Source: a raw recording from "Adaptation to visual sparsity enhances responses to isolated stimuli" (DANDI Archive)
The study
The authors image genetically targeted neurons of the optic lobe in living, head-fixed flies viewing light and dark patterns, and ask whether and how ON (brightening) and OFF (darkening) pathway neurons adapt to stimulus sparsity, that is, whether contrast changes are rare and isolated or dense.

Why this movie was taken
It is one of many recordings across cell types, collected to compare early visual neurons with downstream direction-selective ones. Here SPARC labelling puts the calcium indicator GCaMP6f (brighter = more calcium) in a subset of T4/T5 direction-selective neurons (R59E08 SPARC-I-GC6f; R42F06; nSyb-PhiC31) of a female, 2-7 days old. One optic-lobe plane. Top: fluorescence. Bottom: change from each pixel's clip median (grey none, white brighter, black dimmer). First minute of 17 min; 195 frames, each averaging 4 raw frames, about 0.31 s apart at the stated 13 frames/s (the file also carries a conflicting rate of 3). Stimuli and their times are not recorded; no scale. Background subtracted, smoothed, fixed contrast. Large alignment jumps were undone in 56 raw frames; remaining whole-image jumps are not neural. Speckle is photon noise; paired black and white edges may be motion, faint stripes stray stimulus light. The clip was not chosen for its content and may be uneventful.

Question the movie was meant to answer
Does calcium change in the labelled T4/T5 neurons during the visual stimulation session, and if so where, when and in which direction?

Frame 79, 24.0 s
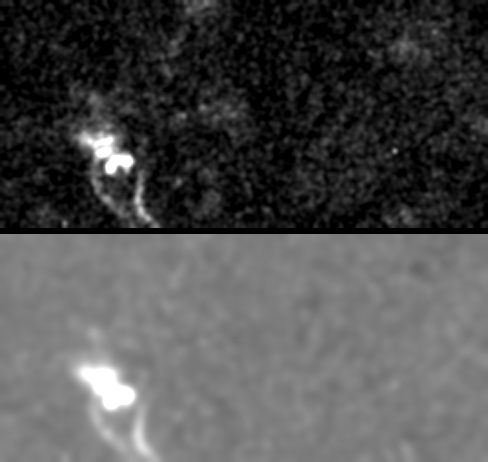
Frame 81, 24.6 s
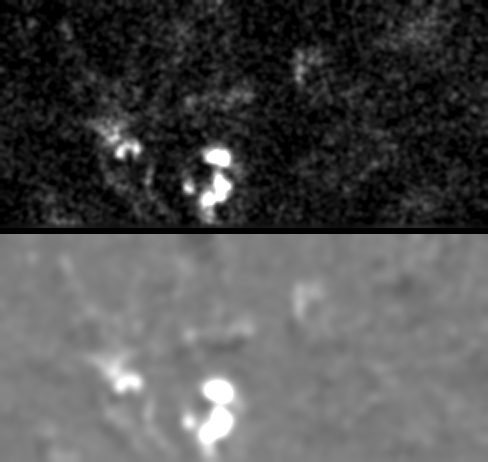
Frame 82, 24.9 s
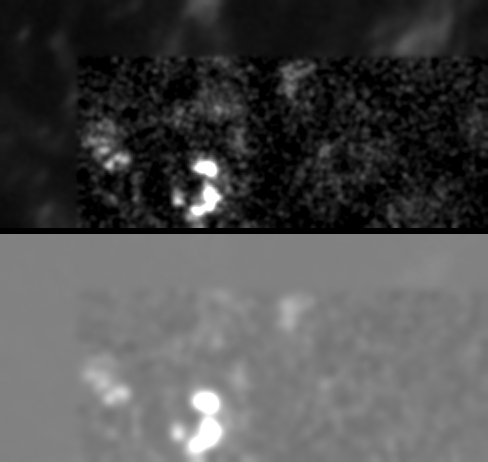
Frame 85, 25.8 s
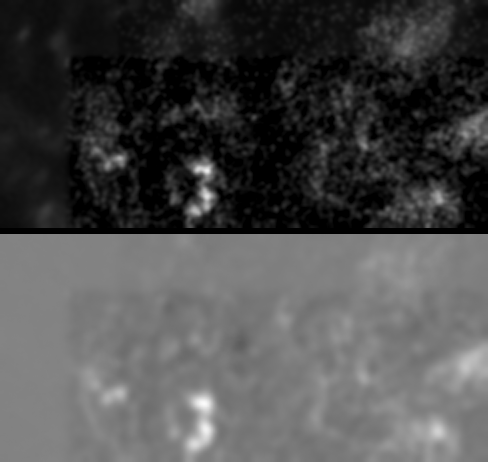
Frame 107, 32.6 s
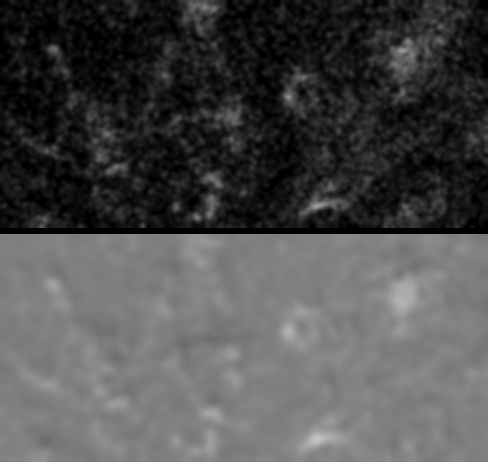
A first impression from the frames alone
The two darkening events recruit almost completely different neurites. Seen: the first arbor and second group saturate during the darkening from 22 s but are only faint around 49-51 s. The central cluster and beaded neurite surge at 46.5 and 47.4 s but do not surge in the earlier darkening. The inferred light change has the same sign both times, so brightness alone does not explain the switch. Established: T5 cells prefer dark edges moving in one of four directions. Inference: these may be T5 groups with opposite preferred directions side by side in one plane. A different focal depth, different stimuli or trial variability are alternatives.

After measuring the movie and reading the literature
Opposite dark sweeps activate different motion-cell branches
When the screen darkened twice, largely different fly motion-cell branches lit up (12 of 13 active sites favoured one darkening at least twofold), most likely because a dark edge crossed in opposite directions and each cell prefers one direction.

The test that would settle this, repeating each sweep and checking that the same neurites return, cannot be run: the clip holds one of each and there is no stimulus log. What follows is therefore a strong but indirect case.

T5 cells in the fly optic lobe respond to dark edges; each of their four subtypes prefers one direction and ends in its own layer of the lobula plate (PMC5582866). The first reader saw two darkenings light up different neurites and suspected T5 groups with opposite preferences.

Stray stimulus light leaves photon noise, which falls at frames 73-92 and 150-169, also where no border fill intrudes. In the first fall the left arbor rises 350 units and the lower swellings 211; in the second, 33 and 26. The central cluster and beaded neurite do the reverse: 25 and 45, then 434 and 286. Of 13 active sites that could be compared, 12 favoured their own darkening at least twofold; at a lower threshold, 12 of 15. Choosing sites by their maximum inflates this, but whole response maps also overlap only at chance.

The order of activation is the added evidence. The first darkening moves left to right through the tissue, the second right to left (site-level rho +0.88 and -0.97). If neighbouring cells view neighbouring points in space, that is what opposite sweeps would give.

A second fly shows responses at nearly the same frames and the same reversal, but more weakly: 32 of 45 sites were twofold selective, overlap was above chance, one ordering failed at a lower threshold, and its light level could not be read. Denser labelling might explain this but was not tested. In the main movie the brightening ramps have no significant order. No non-direction-selective control was available.

A depth shift remains possible but unlikely. All four structures were equally bright just before both darkenings, and sideways shifts do not restore similarity. Border filling and background subtraction change frames 82-90 by about 20 units, far less than the events, and averaging four frames cannot create different sites.

None of this would be new biology. A published T4/T5 protocol from another study opens each recording with bright and dark edges in four directions to sort terminals (PMC13211874), and direction-specific maps exist for this driver (PMC5047565). The source paper could not be read beyond its abstract. Most likely this is a routine probe revealing textbook direction selectivity, unusually visible because labelling is sparse.

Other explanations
1. Focal depth change or misalignment (about 6%). For: 56 raw frames needed jump repair, with 3-5 px offsets in some epochs; depth was not measured independently. The quiet image before ramp ON2 (93-104) correlates only 0.80-0.82 with three of the other quiet epochs. Against: just before OFF1 and OFF2 the four structures have the same brightness (arbor 43 v 46, swellings 34 v 35, cluster 62 v 58, bead 40 v 42), and the quiet images flanking the two darkenings (53-73 and 128-146) correlate 0.89. Shifts do not restore similarity. Depth does not predict an ordered reversal.

2. Edges in different screen locations or at different speeds rather than direction (about 5%). Against: both sweeps activate sites across most of the field width. Cannot be excluded without the log.

3. Trial variability or adaptation (about 4%). One trial each, so not excluded by repetition; the ordered reversal and fly 2 argue against it.

4. Processing. Border fill and background subtraction lower frames 82-90 by roughly 20 units (background 12 to -9) and hide the upper and left margins, so the upper-right OFF2 blob is untestable late in OFF1. This is far below the 286-434 unit events; OFF1 peaks at frames 79-81 precede the fill. No duplicated frames. Four-frame averaging limits timing to 0.31 s but cannot create different sites or opposite order. The one-minute excerpt is what leaves one sweep per direction.

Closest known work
Nearest: PMC13211874 (opened at passages). Same: T4/T5 imaging starts with ON and OFF edges in four directions, used to sort terminals by contrast, direction and layer. Differs: a study of C2/C3 silencing.

PMC5582866 (opened at passages). Same: T4/T5 subtypes in four layers, direction selectivity about 0.8, also with ON and OFF edges. Differs: layer-level analysis.

PMC5047565 (opened at passages). Same: R42F06 driver, separate terminal regions for each cardinal direction. Differs: gratings, not single dark edges.

PMC8371135 (opened at passages). OFF-pathway inputs to T5; background only.

Left as new: nothing in principle, only a sparse-labelled example.

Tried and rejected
- Maps as shifted copies: r at most 0.13 for OFF1-OFF2.
- Loss of one set from the plane: brightness matches before both events, though depth itself was not measured.
- Border fill as the cause of the first darkening: noise in the unfilled region still falls.
- Low-threshold pixel peaks in the main movie gave weak order for ON2 and OFF2 (rho +0.09, -0.14); noise peaks mixed in. Site-level analysis gives a clear order for OFF1 and OFF2 only.
- ON1 order in the main movie: not significant at any threshold.
- A light ramp in fly 2 from noise: not clear.
- Tm3 and Mi1 as controls: time courses do not match.

